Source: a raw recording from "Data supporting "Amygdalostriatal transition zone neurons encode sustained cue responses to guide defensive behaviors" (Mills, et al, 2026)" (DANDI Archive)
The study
The authors image calcium in Drd1a- or Drd2-expressing neurons of the amygdalostriatal transition zone (ASt) in freely moving mice, during a task with a reward tone and a shock tone (unpaired in controls) or contextual fear conditioning, to ask how these neurons represent threat and reward cues and how this relates to defensive behaviour.

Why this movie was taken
It is one of many single-trial recordings, imaged trial 8 of 30, from male Drd2-Cre mouse J895, trained with paired tones. The shock-predicting tone starts at 8.6 s (nominal 10 s); shock or reward deliveries are not logged. The mouse was in the reward port from 1.2 to 6.2 s. One-photon head-mounted Miniscope; indicator unnamed, brighter when a neuron is active. Left: fluorescence, mostly out-of-focus glow. Right: local change from each pixel's baseline (30th percentile), smoothed over space and 3 frames, diffuse background subtracted; active cells are bright spots, paired light and dark edges are residual motion. Motion-corrected by the authors. 140 frames, 3 raw frames averaged in each, about 0.2 s apart, 0 to 28.07 s. Scale not recorded; orientation may be rotated or mirrored. Chosen without regard to content; may be uneventful.

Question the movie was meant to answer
Does activity of Drd2-expressing ASt neurons change around the shock-predicting tone, and if so in which cells, when and for how long?

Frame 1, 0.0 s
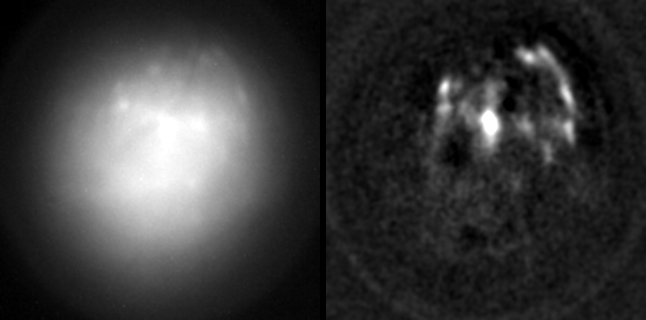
The neurons being filmed are Drd2-expressing cells of the amygdalostriatal transition zone, a striatum-like region bordering the amygdala. In striatal tissue generally, such cells are mostly GABAergic projection neurons that sit near a hyperpolarized rest and fire when convergent excitatory input depolarizes them. Spiking opens voltage-gated calcium channels, and the indicator brightens, decaying more slowly than the spikes themselves. D2 receptors couple to Gi/o and usually dampen excitability, so dopamine may adjust how these cells respond to cues. The trial asks whether a tone this mouse has been trained to link with shock, due at 8.6 s, recruits them.

Well before the tone, and about a second before the mouse enters the reward port, the population is already unevenly active. One centrally placed source, probably a neuron or overlapping neighbours, is far above its own trial baseline, with weaker sources to either side and a small pair on one flank, while most of the field is quiet. This ongoing activity may relate to movement or approach to the port, but one frame cannot say. The curved band along the opposite flank is too long for one soma, so it could be several cells, neurites or residual tissue motion. Any tone response must be judged against this active starting state.

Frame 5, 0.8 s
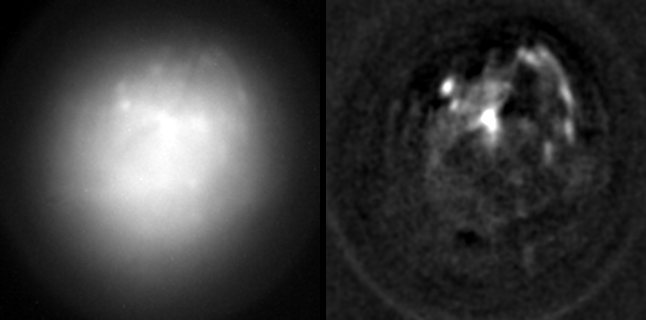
The active cells largely hold their calcium as the mouse nears the port, with no new cell clearly recruited. The central source stays far above baseline throughout, which fits continued firing or the slow decay of calcium and indicator after an earlier burst; less than a second cannot separate these. Its weak neighbour on the side of the curved band fades steadily to about half over the same interval, probably because that cell has stopped firing and is clearing calcium by extrusion and uptake into stores. So these neighbours do not rise and fall as one unit.

On the opposite flank, the outer member of the pair sharpens while its partner gives way to a smaller, displaced spot. Dark rims appear beside them and diffuse signal spreads toward the centre while the mouse is moving fast, so tissue shift during the approach probably accounts for much of this, and I would not call it firing. The curved band loses roughly a fifth of its signal without changing shape. It follows a bright arc that is also present in the raw fluorescence, so it is probably a fixed labelled structure whose brightness varies rather than a single firing soma.

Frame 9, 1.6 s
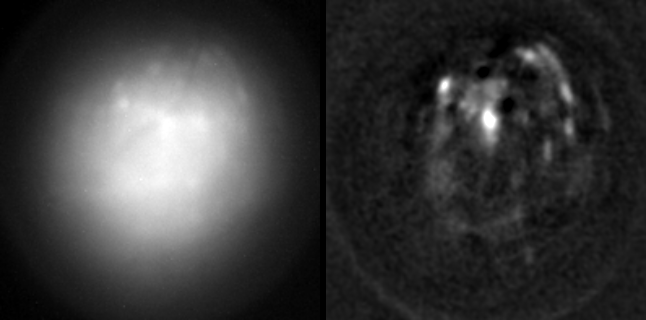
The port entry at 1.2 s brings no burst of newly recruited cells; instead the glow of the whole field, steady until then, begins to fall, by about 1% by 1.6 s. The mouse is stopping, so a loosely active population of out-of-focus neurons and neurites may be quieting, although bleaching or settling of the light source in the first seconds of a recording would look similar. The central source stays far above baseline across the entry, so it is not tied to a single moment of arrival. Its signal narrows to a compact oval as the diffuse shoulder beside it fades, in keeping with quieter neuropil or settling tissue.

The inner member of the flank pair disappears by about 1.4 s while its outer neighbour stays bright. Calcium clearance could do this, but the inner spot had already been displaced and a dark patch now lies near it, so motion remains likely.

Two round dark spots are distinct beside and beyond the central source by 1.6 s. They may be neurons below their own trial baseline, which would suggest they are more active at other times, or places where bright structure has shifted away. The curved band dims only slightly over this interval and keeps its shape, which fits a fixed structure better than brief firing.

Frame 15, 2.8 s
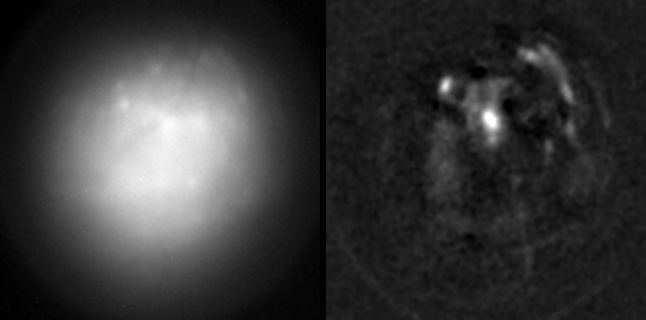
With the mouse now in the reward port and still, the whole field grows quieter while the central source stays strongly elevated. The diffuse glow has fallen about 4% since entry, and no clear new cell is recruited. Fewer active out-of-focus neurons could explain this, but bleaching or light-source settling early in a recording could contribute, so small parallel declines in single cells should not be read as each cell falling silent.

The central source has held for nearly three seconds without an obvious fall, so repeated firing is now more likely than the passive tail of one early burst. Its core may be too bright on this display to show a modest decline, however, and a slow indicator would stretch the tail.

The outer flank cell dims by about a sixth and the small spots at the near end of the curved band by more than half since 1.6 s. Calcium clearance would fit, as would the field-wide fall. The dark spot beside the central source shrinks from about 2.4 s while the source tilts slightly toward it, which favours residual displacement over a neuron recovering from suppression.

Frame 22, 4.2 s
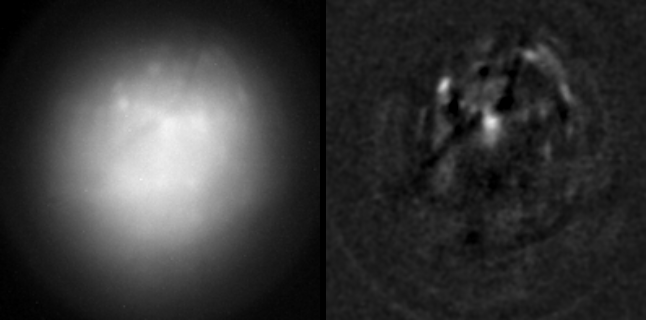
The central source now fades while the mouse is still in the port, more than four seconds before the tone, but it fades together with the rest of the field. Its core stays near maximal until about 3.0 s, then dims gradually through 4.2 s, though still above baseline. Slower firing would let extrusion and store uptake outpace calcium entry. Yet the outer flank cell and the curved band lose a similar or larger share over the same period, and the diffuse glow has dropped about 7% since port entry. A common cause, such as bleaching, a light source still settling or a slow focus drift, therefore explains at least part of the fall, and I would not claim that this one neuron stopped firing. A later tone response anywhere would start from a falling baseline.

The dark spot beside the central source regrows by 3.6 s. From about 3.8 s a dark line extends from it toward the band, and by 4.2 s an oblique one crosses the opposite side. These long, narrow shapes suit blood vessels, whose haemoglobin absorbs light, rather than inhibited neurons, and dark lines lie in the same places in the raw fluorescence. A change in blood volume, a small shift or a focus change could deepen them. No new cell is clearly recruited.

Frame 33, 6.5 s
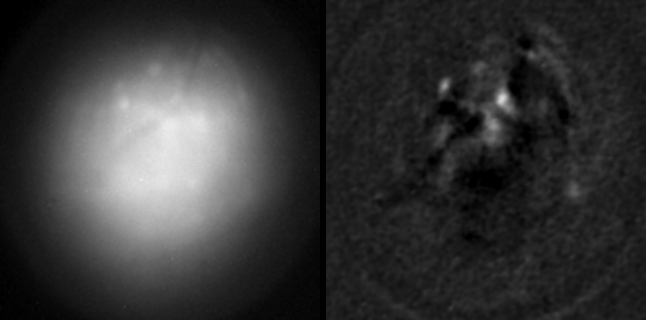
The population now shifts which cells are active around port exit at 6.2 s, still two seconds before the tone. A round, isolated spot on the flank below the curved band appears by 5.7 s and persists through 6.5 s. With no dark partner, it is probably a newly firing neuron, and it begins before the mouse leaves. A second spot, beside the central source, is faint from 5.3 s and brightens sharply between 6.1 and 6.5 s. Spike-driven calcium entry would explain that rise, and a faint point appears there in the raw fluorescence too, but it borders shifting dark structure, so exit movement may contribute.

These two cells rise while the rest of the field still falls, which makes local calcium entry more convincing for them than for anything that merely fades. The central source, the outer flank cell and the band continue their slow decline in step with the diffuse glow, so clearance after firing and a shared optical decline cannot be separated. The dark lines fade by about 5.0 s, return by 6.1 s, then partly break up, which supports vessels over neuronal inhibition.

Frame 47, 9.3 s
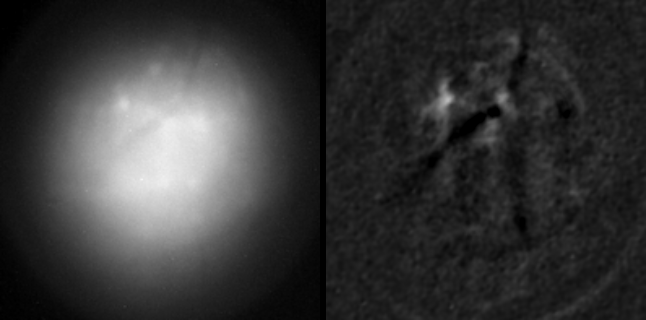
The tone at 8.6 s is followed at once by a field-wide rise in fluorescence, best read as many out-of-focus Drd2-expressing neurons and neurites gaining calcium together. The glow had been flat for over a second; it steps up by 8.9 s and is about 3% higher by 9.3 s, too synchronous and diffuse to resolve into somata. The tissue beside the oblique vessel brightens more than the vessel itself, so a brighter lamp alone is a poor explanation, though a focus change remains possible. Shock-tone trials from two other mice of this dataset also step up at the tone, which supports a real response. The mouse is nearly still, so running does not drive it.

Resolved cells do not join in clearly. The spot beside the central source, bright and compact through 8.3 s after rising from port exit, dims by 8.9 s and is weak by 9.3 s. Ending spikes would let calcium clear, but the later drop coincides with a dark oblique vessel beside it and a second one running lengthwise, so blood absorption or focus probably hides much of its signal. The flank source strengthens and spreads inward from about 7.9 s, before the tone. Far from these central cells, a faint small spot appears around 7 s and weakens by 8.7 s. The isolated cell below the band fades slowly.

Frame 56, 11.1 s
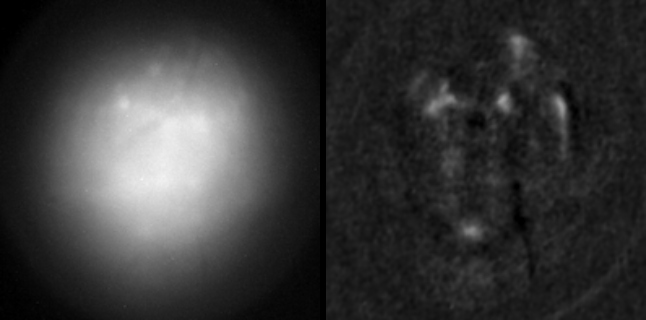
A branched blood vessel dominates the first second and a half after the tone, and only as its shadow retreats does a candidate tone-related neuron emerge. By 9.7 s the separate dark lines join into one forked tree, also visible in the raw fluorescence, which firmly supports absorbing blood over neuronal inhibition. The vessel truly darkens, falling nearly 3% below its pre-tone level by 9.9 s, while the tissue beside it loses much of the brightening that followed the tone. The mouse barely moves until about 11 s, so locomotion is not the cause. A brief rise in blood volume, driven by local activity or by arousal, would darken the vessel and shade the tissue around it, and could cut short the apparent calcium rise. The whole episode reverses by about 11 s, and a small shift or focus change remains possible.

The spot beside the central source reappears at the fork by 10.9 s, so its earlier loss was probably at least partly concealment, not silence. Far from the fork, where a faint spot was present before the tone, a round spot climbs from about 10.5 s and is much brighter by 11.1 s, with no dark partner. Spike-driven calcium entry could explain it, about two seconds after tone onset and while the mouse is still. The curved streak on the flank carries a dark outer edge, suggesting displacement.

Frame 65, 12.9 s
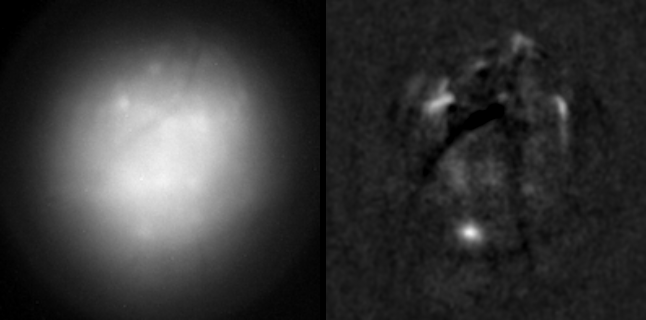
The neuron far from the vessel fork keeps gaining calcium, making it the best candidate so far for a tone-related response. It brightens steadily from 11.1 s into a compact, round spot by 12.9 s, more than four seconds after tone onset. It rises both as the lengthwise vessel shadow fades, by 11.7 s, and as the oblique one returns, so refocusing is now less likely than continued spiking. The climb began while the mouse was nearly still and continues as it moves fast between about 11 and 12.6 s, so movement did not start the signal but could have prolonged it. The late, gradual build-up could reflect the tone, preparation of that movement or an unlogged shock; one trial cannot separate these.

The diffuse glow also climbs until about 11.9 s and then slips back, so part of the wider population may be active with it. The spot beside the central source dims from about 12.1 s, just before a dark patch forms against it and lengthens into the oblique vessel limb by 12.9 s. Calcium clearance may contribute, but renewed concealment is likely. The flank source sharpens along this limb as it forms, which suggests displacement rather than firing. Two diffuse central patches strengthen around 12.3 s, possibly out-of-focus cells or neuropil.

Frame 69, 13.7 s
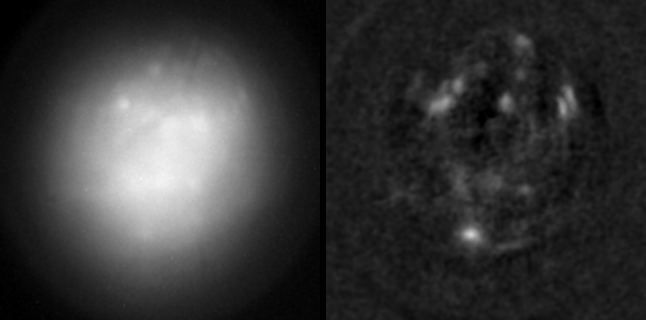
The candidate tone-related neuron has passed its peak and begins to lose calcium, about four to five seconds after tone onset. It was brightest at 12.9 s and has dropped by roughly a fifth by 13.7 s, so firing has probably slowed and extrusion and store uptake now outpace calcium entry. The fall begins as the vessel shadow retreats, so concealment does not explain it.

A second neuron may be joining as the first declines. Beside the flank source, a separate small spot is faint by 12.9 s and climbs steadily through 13.7 s. The tissue moves sideways by only a small fraction of a cell width over this time, too little to create such a spot, and the spot has no deep dark partner. Spike-driven calcium entry is therefore the likelier cause, although focus change is not excluded.

The oblique vessel limb breaks up from 13.3 s and is mostly gone by 13.7 s, as quickly as before. The spot at its end re-emerges in step with this retreat, so its dimming at 12.9 s was probably largely concealment, and its return is not good evidence of new firing. The curved band splits into two parallel streaks and a thin arc appears near the candidate neuron; these edges probably reflect displacement or refocusing.

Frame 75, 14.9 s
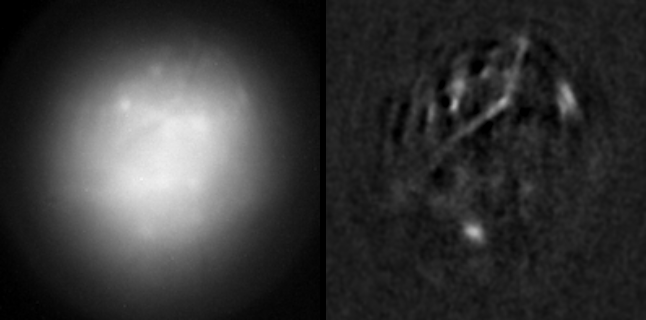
The upper tissue shifts between 14.5 and 14.7 s while the mouse is moving fast, and this, not new firing, explains most of the sudden change. The forked vessel now appears as a bright line with a dark lower edge. It has probably moved off or defocused from its usual position, letting tissue fluorescence through where blood normally absorbs it; slight narrowing could add to this. The shift itself is small, but parallel ripples appear on the flank, its source breaks into points beside dark pits, and the band's two streaks merge at the same moment.

The candidate tone-related neuron survives the shift six seconds after tone onset, though its spot tilts. It had been dimming steadily before the jump and was down by more than a third from its peak by 14.5 s, as expected when clearance outpaces calcium entry.

The separate spot beside the flank source kept climbing until about 14.3 s and also holds its place through the shift, dimming only a little. That persistence supports a second active neuron.

The spot at the fork changes little until 14.5 s and then merges into the bright vessel line. Vessel uncovering could supply some of its signal, so its firing here is uncertain.

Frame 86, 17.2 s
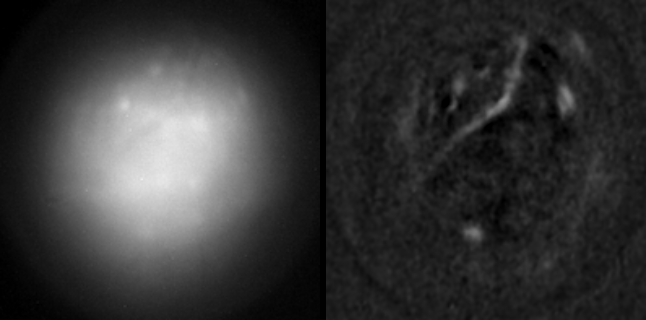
The candidate tone-related neuron is now losing calcium, about six to nine seconds after tone onset. Its spot dims progressively from 14.9 s to 17.2 s while the vessel signal beside the central cells collapses and returns, so the fall does not track that shift. Firing has probably slowed, letting extrusion and store uptake outpace calcium entry. The diffuse glow also drops by nearly 3% between 14.9 and 15.3 s, and the curved band and flank fade as well, so quieting of the wider population or a focus change could contribute. The neuron still sits above baseline, so its elevation has outlasted six seconds, with indicator decay stretching the tail. The second spot beside the flank source stays compact and decays over the same seconds, as a neuron clearing calcium would.

The bright vessel line shrinks to a short stub with a dark edge by 15.3 s, then refills outward from the bend from 16.2 s and spans both limbs by 17.2 s. The collapse comes as fast movement ends, when displacement is plausible. The slower refilling happens while the mouse is almost still, so a steady change in focus, or constriction that reduces blood absorption, suits it better than movement. No new neuron is clearly recruited.

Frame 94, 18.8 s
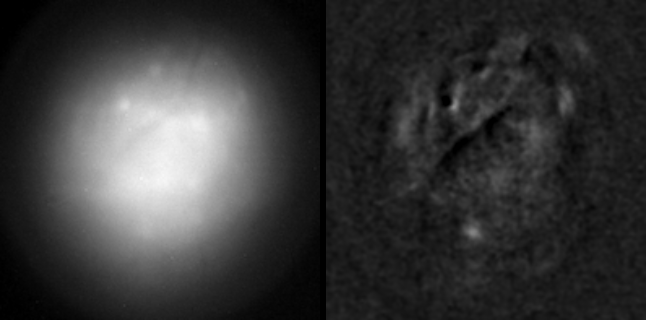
The whole field brightens abruptly at about 10 s after tone onset, probably because many out-of-focus neurons and their neurites gain calcium together. The glow is flat until 18.4 s, then jumps by nearly 6% by 18.8 s, twice the step that followed the tone, while diffuse patches spread beyond the vessel without resolving into distinct somata. The start matches the tone's nominal end at 18.6 s, and the mouse moves fast in the surrounding second, after some three seconds of near-stillness. The end of the tone, a shock delivered then or the burst of movement could each drive the rise; shocks are not logged. In the neighbouring ventral tail of the striatum, about 40% of imaged indirect-pathway neurons responded to footshock, and some signalled movement after freezing (PMC9897731). Movement could also change focus.

The bright vessel line holds through 18.2 s, then fades and its oblique limb turns dark by 18.8 s. Blood absorbs light, so the vessel brightens less than active tissue around it and looks dark after background subtraction, which also argues against a brighter lamp. Its bright upper edge suggests some shift.

The candidate tone-related neuron keeps dimming to about 18.2 s, then recovers slightly as the glow rises, so renewed firing is uncertain.

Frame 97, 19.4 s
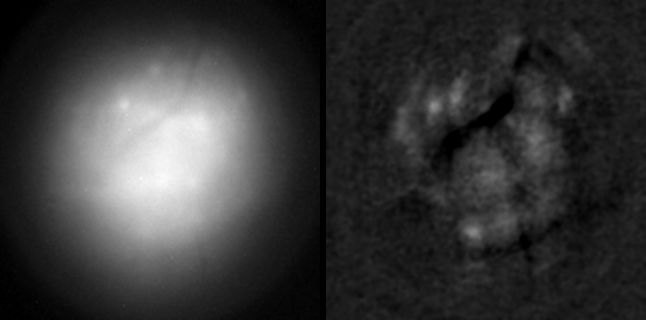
The broad calcium signal has reached a plateau and become patchy, almost 11 s after tone onset. The glow stops climbing near 19.0 s, about 7% above its level before the step, and stays there, so many out-of-focus Drd2-expressing neurons and neurites probably remain active or are clearing calcium slowly. Diffuse patches strengthen on the far side of the oblique vessel limb and extend toward the candidate tone-related neuron, but they do not resolve into somata.

The limb widens and darkens over the same 0.6 s, and its shadow is also clear in the raw fluorescence. From 19.2 s a second, finer branching shadow forms beyond the candidate neuron. Brighter tissue around absorbing blood deepens vessel shadows, but the limb itself also darkens slightly after 19.0 s while its surroundings hold, so more blood in the vessel or refocusing must add to it. The same order, glow first and vessel darkening within about a second, followed the tone's onset.

The candidate neuron brightens only slightly as a diffuse patch grows beside it, so I would not infer renewed firing. On the rippled flank, the dark pit fills while a neighbouring streak rounds into a spot, which suggests tissue settling back rather than recruitment.

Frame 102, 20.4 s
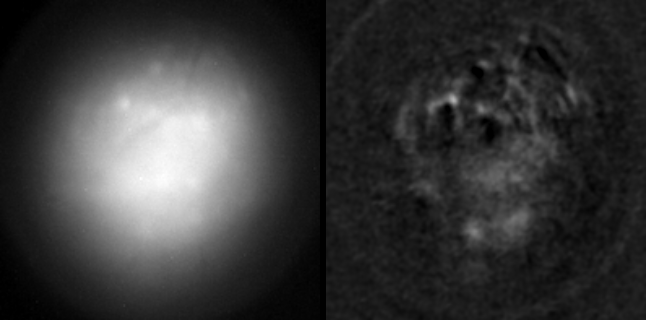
The broad calcium signal persists about 11 to 12 s after tone onset, with the glow at its highest since the step although the mouse has stopped moving. Elevated calcium therefore outlasts the movement, as expected from sustained activity or a slow indicator.

The tissue shifts slightly again at the same time. The oblique vessel limb narrows from 19.8 s and breaks into an isolated dark pit by 20.2 s, and the finer branching shadow beyond the candidate tone-related neuron fades too. Because the surrounding glow stays high, these shadows cannot depend on bulk brightening alone; displacement, focus or a fall in blood volume must contribute. The flank spots fuse into an angular streak above new dark pits, and ripples sharpen on the opposite flank, as expected from movement rather than firing.

The candidate neuron keeps its place but dims slightly by 20.4 s, giving no support for renewed firing; it still holds nearly half its peak signal, partly through the bright tissue around it. The diffuse patch beside it becomes brighter and more compact from 20.2 s. An out-of-focus neighbouring neuron may be gaining calcium there, although refocusing or the retreat of the nearby vessel shadow could also reveal it.

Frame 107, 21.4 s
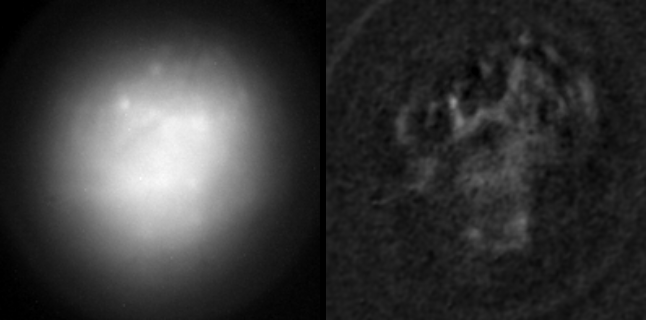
The broad calcium signal is ebbing about 12 to 13 s after tone onset, probably because many out-of-focus neurons and neurites are firing less and clearing calcium. The central diffuse patches soften gradually from 20.8 s, while the raw glow changes little, so the decline is modest. By 21.0 s their remaining signal ends at a fairly straight lengthwise margin, which firing neurons alone would not explain. A vessel or tissue shift probably shapes part of it.

The candidate tone-related neuron also dims and stays only slightly above baseline, consistent with continued clearance. The patch beside it holds until about 20.8 s, then weakens and sharpens along the same margin, weakening the case for a newly active neighbour that I raised at 20.4 s.

Near the central cells, the dark pit fades and a thin, bent, branched bright line joins up from 21.0 s, as the flank streak shrinks toward it. This rapid reversal, resembling the vessel line of 14.9 s, again favours tissue or focus shift over recruitment.

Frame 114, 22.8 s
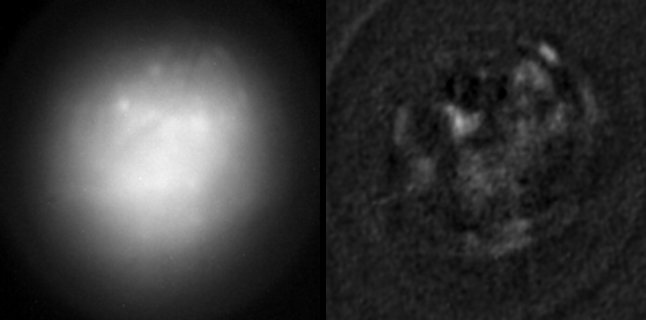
The tissue shifts again about 13 to 14 s after tone onset, and no neuron is convincingly recruited. The bent bright vessel line loses its long limb by 22.2 s, and the signal at its bend contracts to a compact spot, then grows into a wedge by 22.8 s as dark patches change shape beside it. A central neuron could be gaining calcium there. However, the wedge sits where the line was and its outline changes with the dark patches, so vessel or tissue repositioning is more likely.

At the tissue margin beyond the vanished limb, a short elongated source brightens steadily from 21.8 s. Spike-driven calcium entry could produce such a ramp, but parallel dark and bright edges beside it also fit displacement.

The candidate tone-related neuron fades into a weak, diffuse band, consistent with clearance, although the shift may blur it. The straight margin near the central patches breaks up by 22.8 s, supporting a vessel or tissue edge rather than a boundary between active and silent cells.

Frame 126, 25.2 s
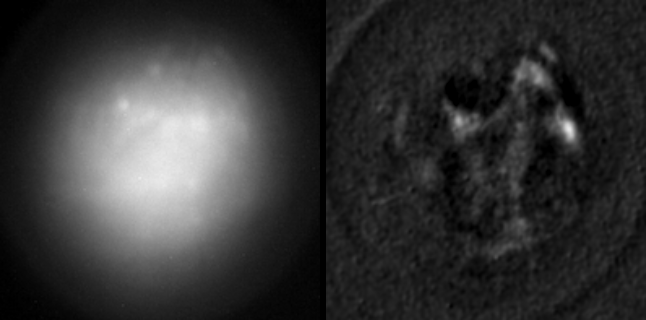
The calcium glow keeps ebbing about 14 to 16 s after tone onset and levels off near 24.4 s, as the diffuse central patches fade, consistent with many out-of-focus neurons clearing calcium while the mouse is almost still. One source at the tissue margin rises against that trend. It is weak at 24.0 s, then becomes a bright, compact oval by 25.2 s, a speed that suits spike-driven calcium entry. It sits exactly where a source near the end of the curved band was bright when the trial began, as a recurrently active neuron would. The tissue drifts over these seconds, but by far too little to create the oval by sliding a bright edge into place. The dark band that deepens along its outer side, where a faint bright arc had been, still leaves a change in focus possible. The elongated marginal source flagged at 22.8 s dims from about 24.0 s, ending its ramp.

The central wedge holds its place while a dark cleft beside it opens by 24.0 s and closes by 25.2 s, slightly strengthening the case for an active neuron. Yet a thin bright line then extends from it, resembling the earlier vessel line, so vessel repositioning remains likely. The candidate tone-related neuron has faded to baseline, with no sign of renewed firing.

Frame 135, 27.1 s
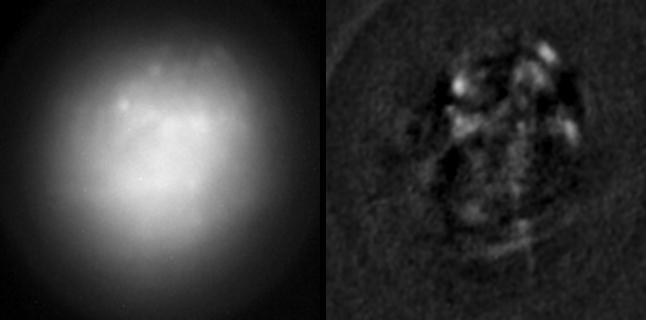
A small neuron beyond the central wedge is probably gaining calcium about 18 s after tone onset, too late to be a simple response to the tone starting. The dark patch there fills in by 25.8 s, then a round spot brightens steadily through 27.1 s while the overall glow is flat. It lies at the same place as the second spot seen beside the flank source around 14 s, which peaked and decayed there, so the same neuron is probably active again. The tissue shifts by only a small fraction of a cell width meanwhile, so sideways displacement cannot supply the signal. The dark edge beside the spot, and a new dark pit on the wedge's other side, mean that refocusing is not excluded.

The elongated source at the margin brightens again over the same second, while the compact oval near it dims. These opposite changes rule out uniform brightening, and would fit one cell firing while another clears calcium, though slow tissue tilt could contribute. The wedge persists as its thin line fades and faintly returns, which favours a source separate from the vessel. The candidate tone-related neuron shows no recovery; a thin streak sharpening near it suggests displacement.

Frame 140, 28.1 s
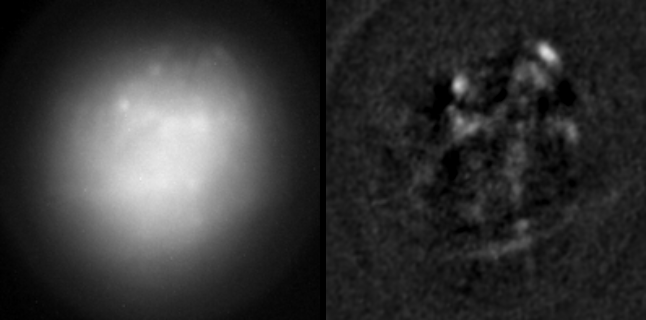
Drd2-expressing cells at the tissue margin diverge as the trial ends, 18 to 19 s after tone onset. The source beside the paired diffuse patch brightens steadily into a compact oval, while the other marginal source loses calcium signal over the same second. The dark gap between them changes little, which makes a sudden displacement less likely. Spike-driven calcium entry in one cell and clearance in the other would fit, though slow tilt of the tissue remains possible.

The recurrent spot beyond the central wedge stops brightening, holds, then softens slightly by 28.1 s. It persists as a compact source, so a neuron is likely, although its dark edge remains. The wedge barely changes. The diffuse patch nearest the lower streak fades, and the candidate tone-related neuron shows no recovery.

Overall, this trial holds two field-wide rises, a small one at tone onset and a larger one near the tone's nominal end, and one resolved neuron with a slow rise lasting several seconds after the tone, among ongoing activity, vessel shadows and tissue shifts. Linking any of them to the tone would require other trials.

